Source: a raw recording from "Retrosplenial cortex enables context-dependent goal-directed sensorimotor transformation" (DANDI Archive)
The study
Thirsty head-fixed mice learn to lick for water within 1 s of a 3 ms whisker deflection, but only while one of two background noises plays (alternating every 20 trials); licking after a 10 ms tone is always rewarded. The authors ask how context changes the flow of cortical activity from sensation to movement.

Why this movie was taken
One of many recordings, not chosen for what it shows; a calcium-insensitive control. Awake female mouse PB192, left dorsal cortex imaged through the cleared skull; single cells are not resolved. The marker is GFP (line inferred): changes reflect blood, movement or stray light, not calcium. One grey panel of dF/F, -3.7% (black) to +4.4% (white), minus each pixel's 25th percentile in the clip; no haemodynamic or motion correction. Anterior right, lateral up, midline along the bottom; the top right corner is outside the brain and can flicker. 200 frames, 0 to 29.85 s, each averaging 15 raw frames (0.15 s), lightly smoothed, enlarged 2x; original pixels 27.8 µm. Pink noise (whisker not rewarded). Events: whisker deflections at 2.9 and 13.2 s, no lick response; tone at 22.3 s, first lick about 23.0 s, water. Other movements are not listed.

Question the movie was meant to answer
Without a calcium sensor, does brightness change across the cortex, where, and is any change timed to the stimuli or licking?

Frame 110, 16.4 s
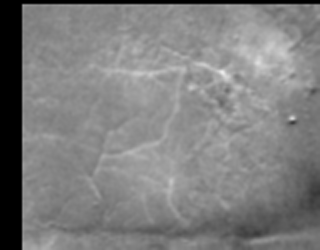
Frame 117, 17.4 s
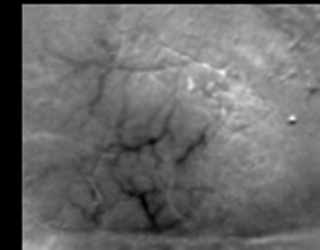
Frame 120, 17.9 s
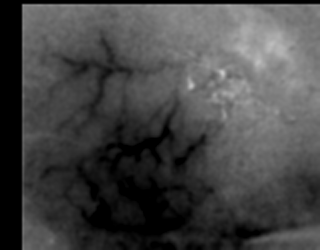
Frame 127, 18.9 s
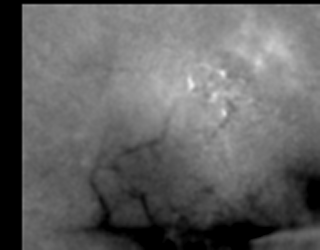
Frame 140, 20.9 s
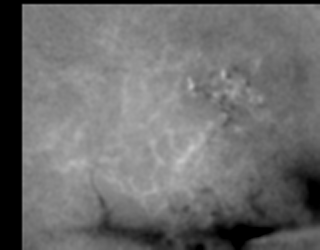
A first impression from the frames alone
Frontal brightness follows the sinus and may be venous rather than tissue signal. Seen: the patch at the anterior medial edge goes below the display floor with the midline at 18.8-20.9 s, above the ceiling with it at 22.5 s, and stays bright with it to about 26 s. A short curved frontal vessel is dark at 21.3-22.4 s and bright on closely matching coordinates as a forked vessel at 23.3-26.4 s. Inference: these are frontal veins or a venous confluence tied to the sagittal sinus. It matters because a large frontal rise 0.2 s after the tone and before licking could be mistaken for premotor activation.

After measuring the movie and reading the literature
Frontal edge brightens with midline vein, without calcium
In one mouse with no calcium sensor, the front-midline edge of the imaged brain darkened and brightened with the large midline vein, including a jump just after one tone and before licking, so a signal that is not calcium can look like early frontal activity; whether blood or movement caused it was not tested.

The decisive tests could not be run: no reflectance, mean image or behaviour video. That the signals are venous blood is inferred. GFP excludes calcium only if the inferred line is right.

The observation itself holds, for one episode in one mouse. The anterior medial edge goes dark and then bright with the midline sinus (r 0.92; 0.94 in frames 106-180). This survives removal of the whole-brain mean (0.92, shift-null maximum 0.41) and of clipped frames (partial 0.80). Dark and later bright patches are one place (map r -0.91), and the forked vessel inverts at zero shift (-0.85). The signals are not identical: the edge minimum comes about 1.7 s after the sinus minimum, fork contrast lags by about 1 s, and 55% (sinus) and 40% (edge) of the rebound precede the jump.

Several results narrow the reading. Outside the episode, the edge-sinus link beyond the whole-brain mean is only 0.25 and the fork does not follow the edge (0.17). Neighbouring medial frontal boxes are as coupled as the edge. Across movies, 5 of 6 exceed every circular shift; RD039 does not, and in PB200 posterior cortex is equally coupled. The fork is clear in 1 of 2 movies of this mouse.

A venous reading remains the best one. In the episode the fork moves with two presumed veins (0.83, 0.92) and against the arterial-looking tree (-0.72). Mouse anatomy places the sinus origin and rostral rhinal veins at the front of the frontal lobe.

The jump at 22.5 s falls in one 0.15 s frame, after the tone and before the lick. The off-brain corner does not rise, so a light flash is unlikely. Fine texture changes in that frame and a fixed bead moves from the next, so movement of the brain, abrupt displacement of venous blood, or both could cause it. Comparable sinus rises follow 6 of 12 lick trials and 2 of 4 no-lick trials, so neither a tone response nor a link to licking is established.

Sinus regression removes most of the step from whisker M1/M2 but leaves about 0.5 to 1.5 in anterolateral and tongue/jaw motor cortex, and its slope changes twofold with the fit window. The claim therefore fits the medial frontal border, not frontal cortex generally.

The source paper, in the passages read, describes GFP controls lacking the sensory pattern and does not mention veins. PMC12119086 already reports behaviour-timed GFP signals and suspects the sinus in cingulate cortex; PMC11931294 reports early emptying of sinus draining veins. What remains is a directly visible single example of a known confound.

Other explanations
1. Brain or skull movement or defocus alone. For: texture changes in the jump frame and the bead from the next frame. Against: edge-sinus partial r stays 0.89 with bead displacement and whole-brain mean removed, and the slow dark phase has no bead. But the bead reports in-plane movement, so axial movement is untested. Sole cause of the jump 0.35, of the whole dark-then-bright pattern 0.1.
2. Illumination or stray light. Against: off-brain corner does not rise, pattern inverts in place. 0.03.
3. Frontal tissue blood volume, not a vein. For: patch is diffuse, neighbouring medial frontal boxes equally coupled. Against: edge follows the sinus and not lateral cortex (0.92 versus 0.17). 0.2 for the edge; more likely for lateral frontal cortex.
4. Fork is an artery. Against: opposite sign to arterial-looking tree in the episode. Not excluded; 0.2.
5. Mask circularity. Vessel masks were drawn on this episode. In the second PB192 clip they gave fork-edge 0.63 and fork-anterior vein 0.75, but small amplitude, uncertain registration and no clear fork by eye; outside the episode in the main movie fork-edge is 0.17.

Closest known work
Nearest: PMC12119086 (opened, passages). GFP in two-photon and widefield mouse cortex gives behaviour-timed signals comparable to sensors', and the authors suspect the superior sagittal sinus contributes more in anterior cingulate cortex. Same: GFP, midline frontal, sinus as suspect. Left as new: only that the sinus is in the field and tracks the anterior medial edge directly, in a tone/lick task.
PMC11931294 (opened): draining veins at the sagittal sinus lose haemoglobin early at locomotion onset, before arteries fill; this would brighten GFP. Differs: reflectance, running, somatosensory window.
PMC4466257 (opened, passages): mouse rostral rhinal veins join the beginning of the sagittal sinus. Anatomy only.
PMC4181491 (search abstract only, not opened): most dural vessels constrict during locomotion.
PMC8285666 (search abstract only, not opened): widefield calcium imaging of whisker-cued delayed licking; does not address this in the abstract.

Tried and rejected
Single sinus regressor as a clean-up: unstable. Edge slope 0.49 fitted to frames 1-105, 0.97 over the clip; the early fit overcorrects frontal motor areas (-0.5 to -0.95) and leaves +2.9 at the edge. Fork as a general venous marker: fails outside the episode. GCaMP sinus regression: no early frontal rise remained, but with 5 stimulus trials in two mice it says nothing about calcium. Whole-frame texture registration after frame 152 gave implausible shifts and was not used.
Processing: F0 and the 25th-percentile subtraction are constants per pixel and cannot create shared time courses; 0.8 px smoothing cannot link regions tens of pixels apart; clipping flattens peaks, but the link survives without clipped frames. Averaging 15 raw frames limits timing to 0.15 s, so the true rise and its order relative to movement are unresolved. Excerpting matters: the one 30 s excerpt contains the episode that carries most of the specific coupling.

